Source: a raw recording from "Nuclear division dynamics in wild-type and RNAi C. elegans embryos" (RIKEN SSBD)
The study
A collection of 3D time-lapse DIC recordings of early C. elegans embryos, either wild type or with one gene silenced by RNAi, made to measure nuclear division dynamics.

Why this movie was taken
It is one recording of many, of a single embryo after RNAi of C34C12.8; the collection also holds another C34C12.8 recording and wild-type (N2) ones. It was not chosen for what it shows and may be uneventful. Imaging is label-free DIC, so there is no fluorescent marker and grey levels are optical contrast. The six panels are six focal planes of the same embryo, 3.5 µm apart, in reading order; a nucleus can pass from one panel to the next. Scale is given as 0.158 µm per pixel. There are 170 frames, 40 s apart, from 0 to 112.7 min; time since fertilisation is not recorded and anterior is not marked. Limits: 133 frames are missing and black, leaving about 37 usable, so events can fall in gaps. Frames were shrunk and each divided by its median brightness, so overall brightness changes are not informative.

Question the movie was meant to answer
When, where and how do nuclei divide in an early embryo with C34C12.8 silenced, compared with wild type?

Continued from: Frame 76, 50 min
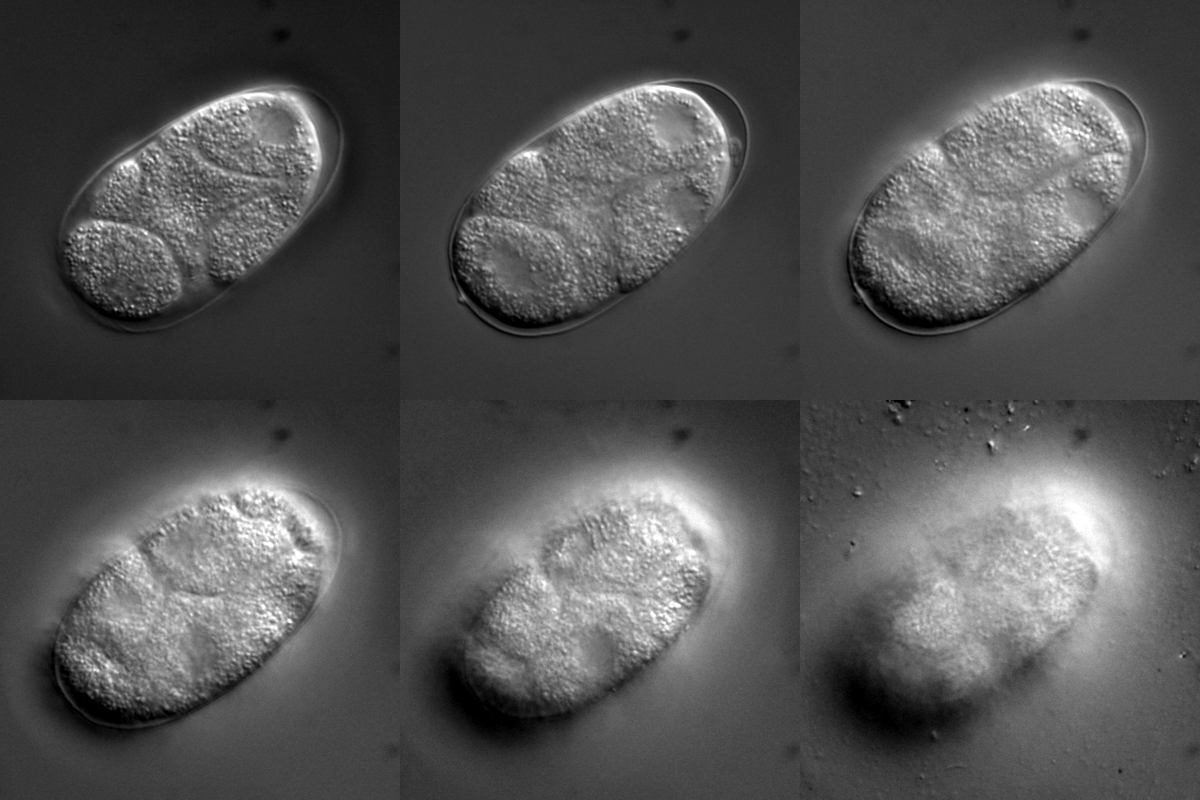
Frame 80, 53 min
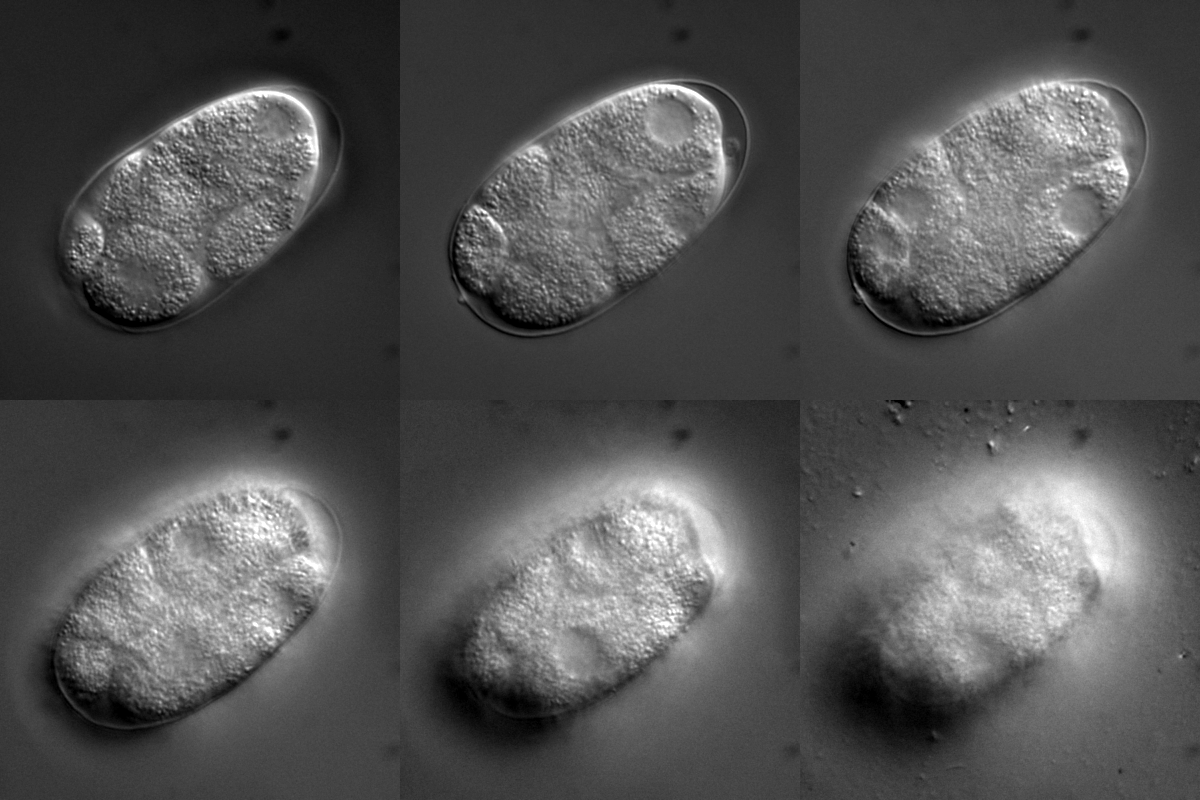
P2 has divided, completing the four-cell-stage divisions as far as this lineage can be followed. Its rounded outline at 50 min was replaced by 51 min by a small cell at the posterior tip and a larger sister, separated by a notch; by 53 min a curved membrane clearly outlines the small cell. Partition within about 1.3 min fits a spindle that had already segregated, or was segregating, its chromosomes at 50 min.

The unequal sizes suggest a small germline P3 and larger somatic C, as in wild type, where PAR polarity displaces the spindle. Each has one granule-poor nuclear area, P3's lying deeper, so segregation appears successful. The nucleus just anterior to P3, presumably E's, has become a clear disc, and P3 normally contacts E. Another in the deeper planes is presumably MS's. Both fit EMS daughters in interphase.

ABa's daughters remain in interphase, their nuclei now rounder and sharper as they grow. Deeper cell borders have softened, consistent with post-mitotic relaxation.

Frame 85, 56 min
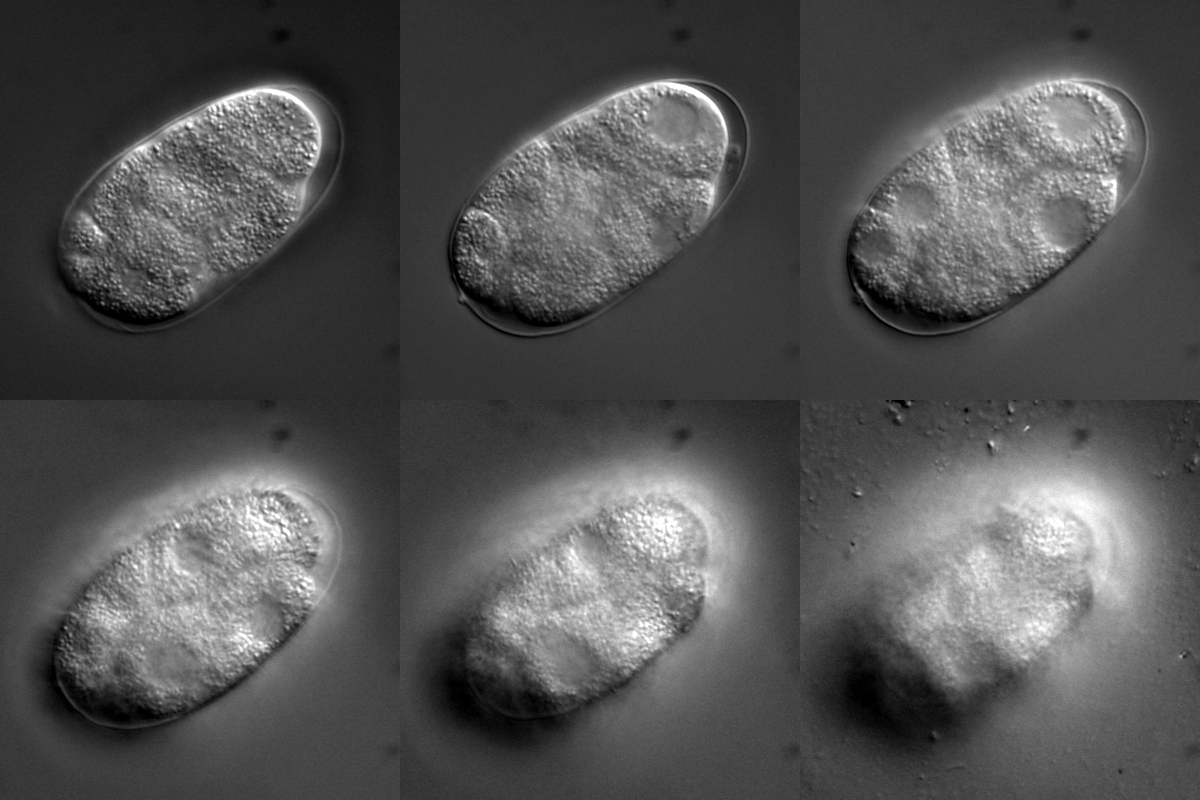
The embryo is between division rounds: no new division is visible, and its cells are relaxing against one another as their nuclei grow and recentre. ABa's two daughters are still in interphase. One nucleus now shows clearly across two adjacent focal planes, while the other has become a larger, more distinct disc and moved inward from its cell's outer edge. Nuclear import probably drives the swelling, and dynein pulling on microtubules probably does the centring. A deep nucleus, probably in an ABp daughter, is similarly large. Their similar progress fits the synchrony of AB cells, and their size suggests late interphase, though their envelopes appear intact.

Posteriorly, P3 has flattened against its neighbours, its strongly curved border becoming fainter. The presumed C cell has also lost its rounded outline. Its nuclear area has faded in the most superficial plane without appearing in any deeper one, so it probably lies just above the filmed planes. This fits falling cortical tension and spreading contacts after P2's division. The presumed E nucleus is rounder and clearer, consistent with interphase growth, but its lineage remains inferred from position.

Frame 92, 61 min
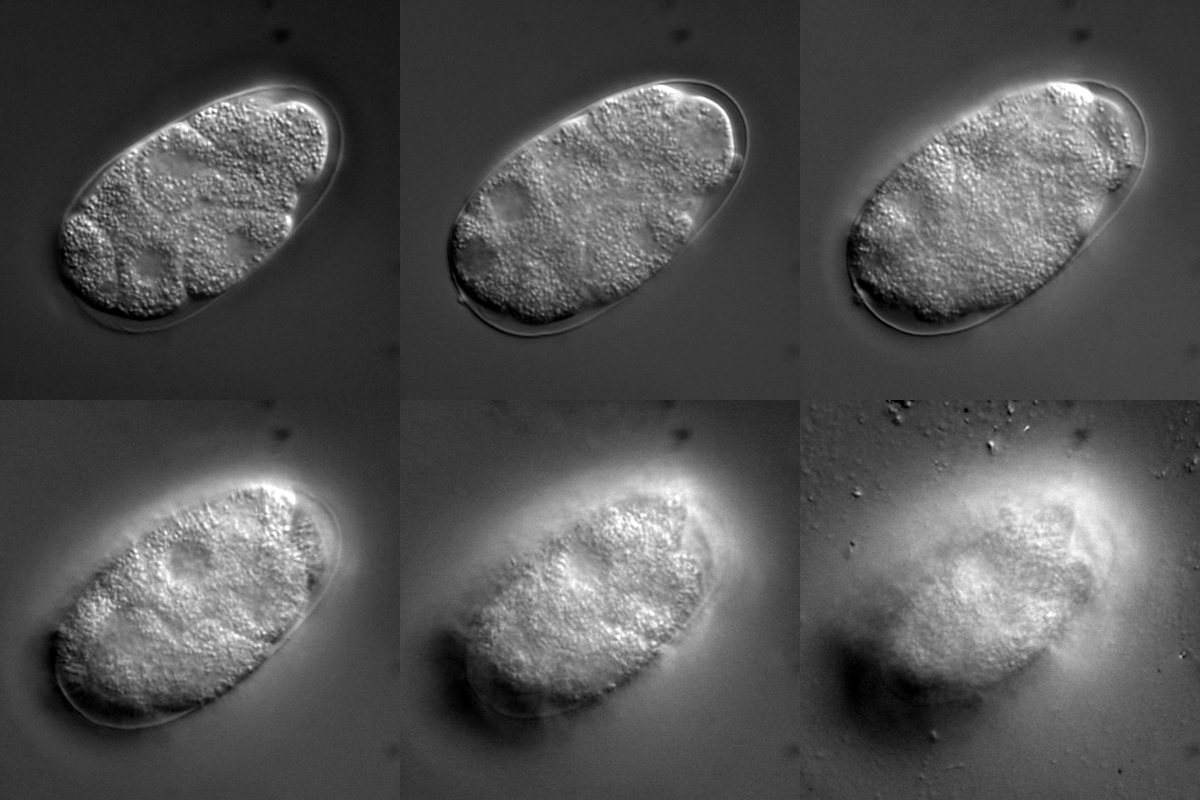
The AB lineage has gone through another mitosis nearly together, ahead of the posterior cells. At 58 min the ABa daughters' nuclear areas had turned less distinct, while deep on the ABp side the nucleus had become a large, blurred clear area, consistent with envelope breakdown and spindle assembly in each. By 61 min these areas are gone. Only smaller, vague granule-poor areas remain at the anterior end and near the flank surface, probably daughter nuclei re-forming, and new clefts and sharp cell borders cut both regions. No spindle or segregating chromosomes were caught, so completed cytokinesis is not proven everywhere. The near-simultaneous change fits AB synchrony and extends it to an ABp daughter.

P3 and the presumed E and MS cells remain in interphase, each keeping a rounded nuclear area, consistent with the slower cycles expected there. P3's and E's now appear one plane nearer the surface, which could be embryo roll or focus drift.

Superficially, a cell beside P3 with a crisp, intact nucleus lies where C formed when P2 divided; it is probably C back in view, still in interphase. About 14 minutes after ABa's daughters were first seen, nothing indicates gross delay.

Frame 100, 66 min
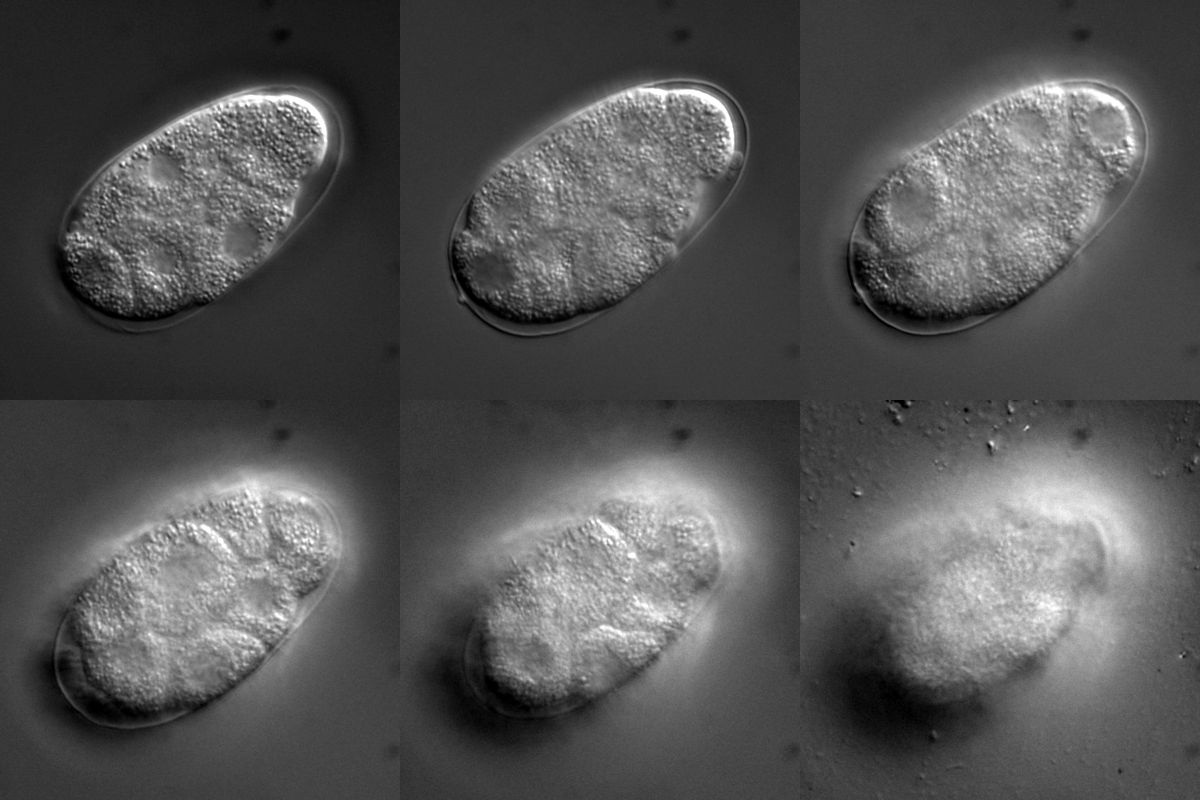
The anterior AB descendants have finished mitosis and re-entered interphase. By 63 min two round nuclei with distinct edges had replaced the vague clear areas at the anterior end, and by 66 min membranes separate their cells there. This supports the 61 min reading of division, with envelopes re-forming around segregated chromosomes. The flank clefts have also smoothed, and the superficial flank nuclei are clearer, consistent with falling cortical tension and post-mitotic nuclear growth, perhaps in ABp descendants. A new round nucleus deep in the posterior appeared at 63 min, within the region whose large nucleus had dispersed by 61 min, so it is probably an ABp granddaughter.

The presumed E cell is still in interphase, but its nucleus has enlarged greatly and moved inward, now lying a plane deeper. A deep middle cell, perhaps MS, also has a larger, softer-edged nuclear area and by 66 min bulges against its neighbours along strongly curved borders. It may be rounding as mitosis approaches, though no spindle is visible. In wild type, MS and E likewise divide after the AB cells. P3 keeps its nucleus, and the presumed C nucleus, superficial beside it, is still present.

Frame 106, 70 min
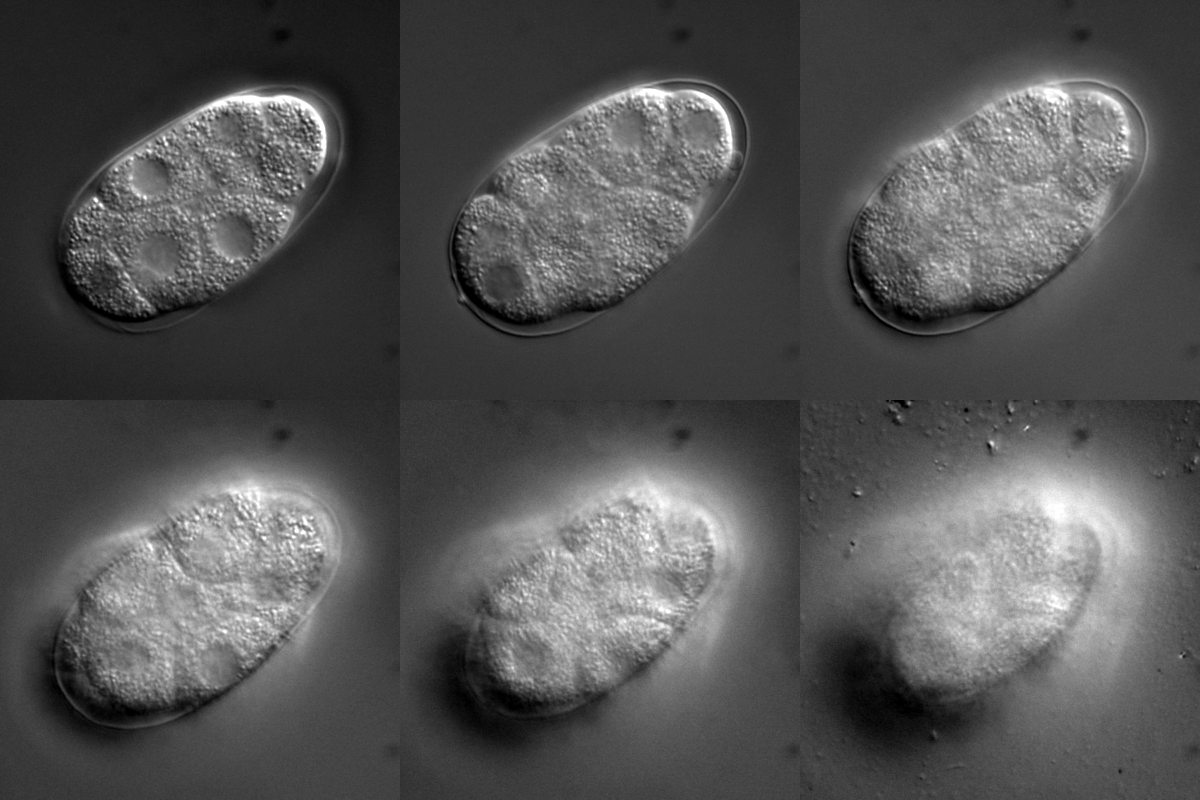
The embryo is again out of step: AB-derived cells are growing through interphase while the presumed E and MS cells have probably divided. The flank and superficial AB nuclei have become larger, rounder discs with crisp edges, so their envelopes are intact and nuclear import is probably still swelling them. The deep posterior nucleus, probably also of ABp descent, is likewise sharply outlined. The anterior nuclei remain distinct but now show in shallower planes, probably because the cells shifted or the embryo rolled.

E's large disc is gone, and a smaller, faint nuclear area has appeared against P3 beside a new flank notch, consistent with a daughter nucleus re-forming. MS's large clear area has also gone; a cell farther anterior, bounded by a new cleft and a curved membrane, holds a rounded nucleus that may be an MS daughter's. This supports the mitotic rounding suggested at 66 min, although neither spindles nor complete daughter pairs can be traced.

P3 keeps a rounded nucleus. The presumed C nucleus, beside P3 near the surface, is now the largest there and softer-edged than the AB nuclei, so C may be the next to enter mitosis.

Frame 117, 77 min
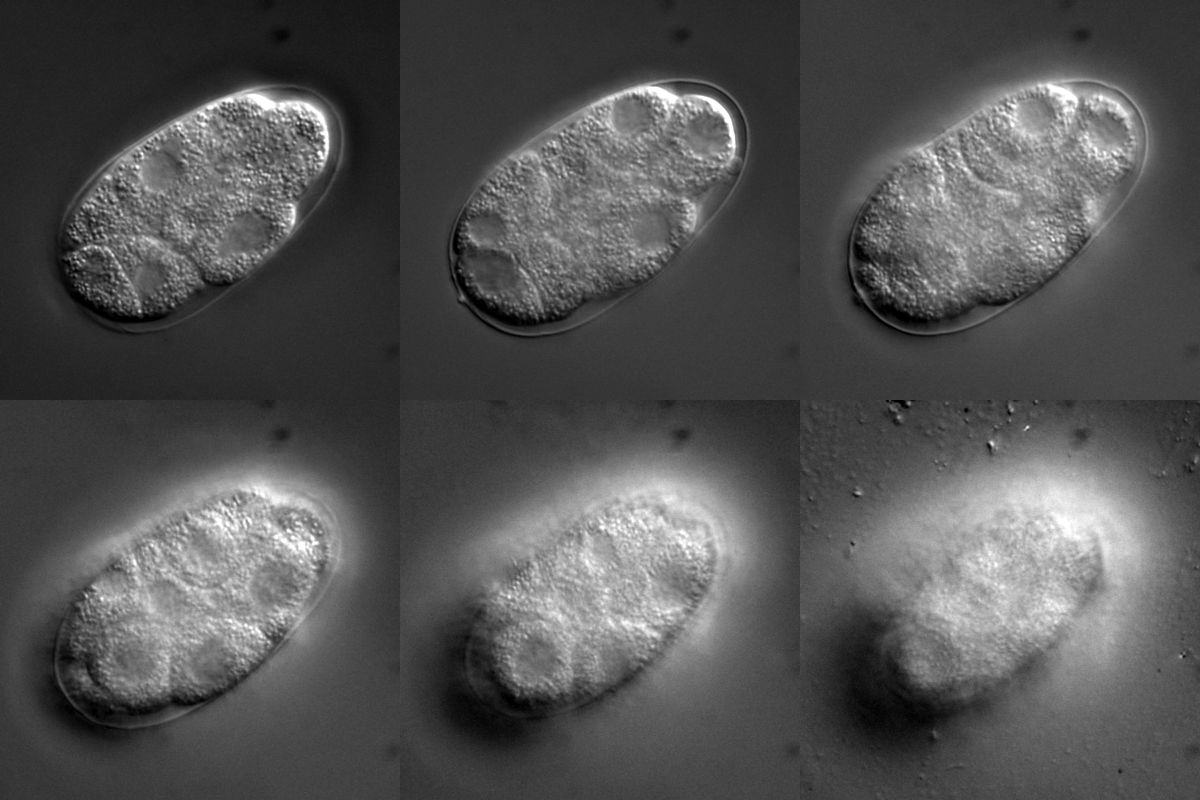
The presumed C cell has probably divided, while the AB cells reach late interphase. At 71 min C's superficial nucleus beside P3 was large and soft-edged; by 75 min a small, crisp nucleus lay there in a rounded cell behind a new cleft. This fits envelope breakdown, division and re-formation, although its sister was not found. The presumed E and MS daughters are also in interphase: a small nucleus beside P3 has sharpened, and others lie deeper along E and MS's former side, within strongly curved membranes.

The AB nuclei are near their largest. The two anterior nuclei have swollen into sharp discs, and a deep anterior nucleus, present since 63 min, has become distinct as it grew. The deep posterior nucleus is larger and still smooth-edged. At least one flank cell, probably also AB-derived, may be nearing mitosis: its round, crisp nucleus has become a larger, elongated area spanning two focal planes, with softer edges. This could be early envelope breakdown, although no spindle or chromosomes can be seen.

P3's nucleus has grown and become angular beside a sharp new cell border, from rounding or crowding. P3 has therefore not yet divided, whereas E, MS and C probably have.

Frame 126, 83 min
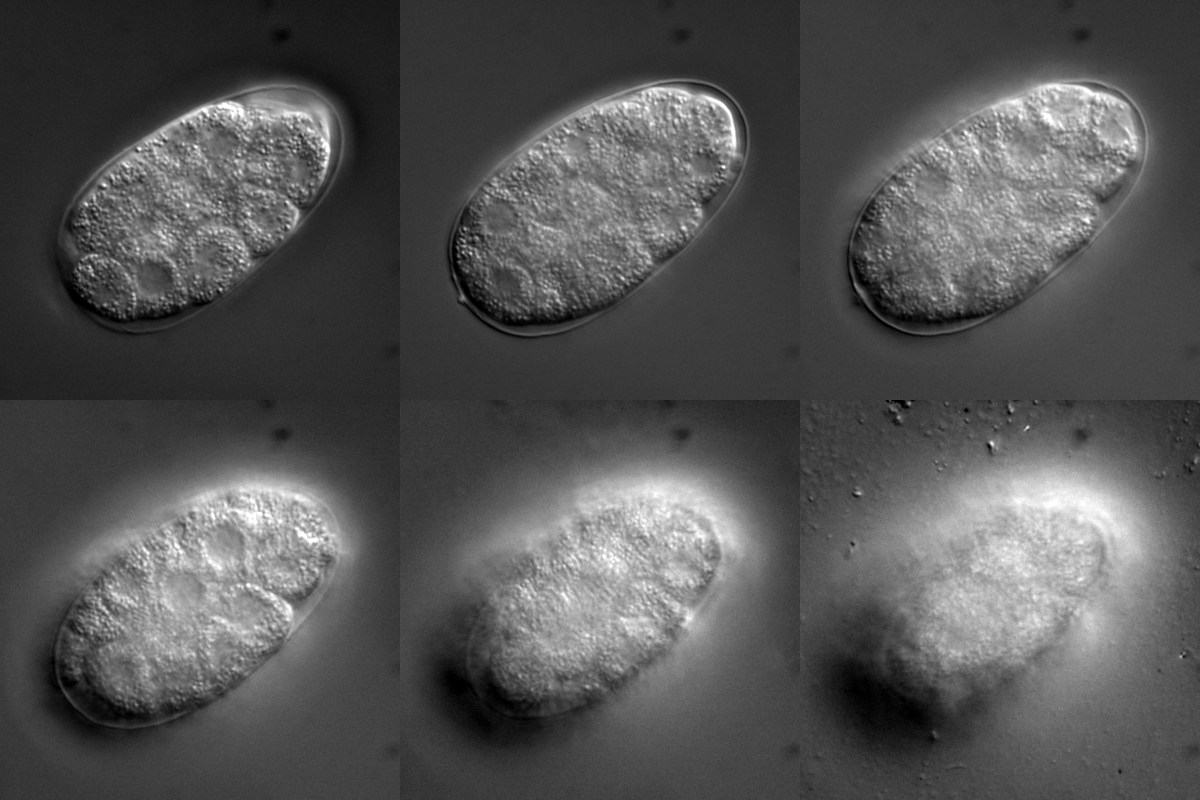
Another wave of division has swept through the AB descendants. The flank cell whose nucleus looked enlarged and soft-edged at 77 min lost that large clear area by 80 min. By 83 min a sharp membrane and a surface notch separate two smaller, rounded cells there, each with a pale nuclear area. This supports the earlier reading of approaching mitosis, although the spindle itself was not caught.

The two large anterior nuclei, the deep anterior one and the deep posterior one all lost their crisp discs between 78 and 80 min, consistent with near-synchronous envelope breakdown. This timing supports AB descent for the deep pair. By 83 min several smaller nuclei lie across different planes at the anterior end, probably in re-formed envelopes, but they cannot be paired securely as sisters. Meanwhile the nuclei attributed to E, MS and C daughters stayed intact, so the wave is lineage-specific. AB nuclei broke down about 21 min after the previous AB round, against about 15 and 18 min in two wild-type recordings of this collection. That is a modest lengthening at most, and temperature is not recorded.

The P3 nucleus is smaller and rounder beneath a curved border, but division there is unproven.

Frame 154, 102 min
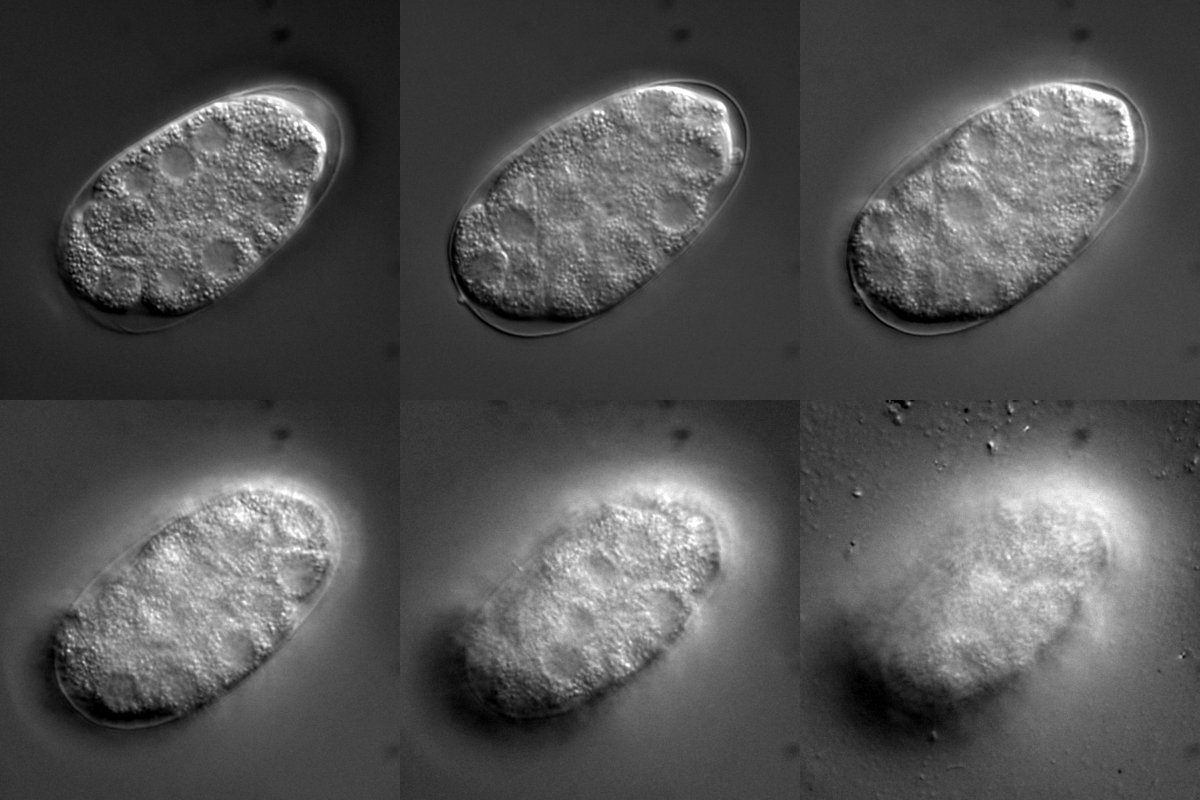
The AB descendants have rebuilt their nuclei and are probably still in one long interphase. Small nuclei re-formed by 84 min and had become crisp, rounded discs by 89 min. At 102 min similar or slightly larger discs lie along both flanks and in the deeper planes, so their envelopes are intact. An extra AB division between these times is unlikely: in two wild-type recordings of this collection, the corresponding cycle, from one envelope breakdown to the next, lasted about 25 min. Individual nuclei cannot be matched across the 13 minutes without images, and slower lineages may have divided in it.

On the flank, the two rounded cells separated by a notch have flattened into a smoother outline, and a large, distinct nucleus lies near that surface. This fits falling cortical tension and nuclear growth after the earlier division.

The cells at the posterior end remain mechanically active: a strongly curved membrane wraps a small cell, and a new surface cleft and wider shell gap lie nearby, consistent with rounding around a recent or approaching division. In wild type, gastrulation begins at 26 cells, when Ea and Ep move inward [PMC3583717]. A large nucleus now lies in the interior, but it cannot be traced from the surface. Nothing indicates general cell-cycle arrest.

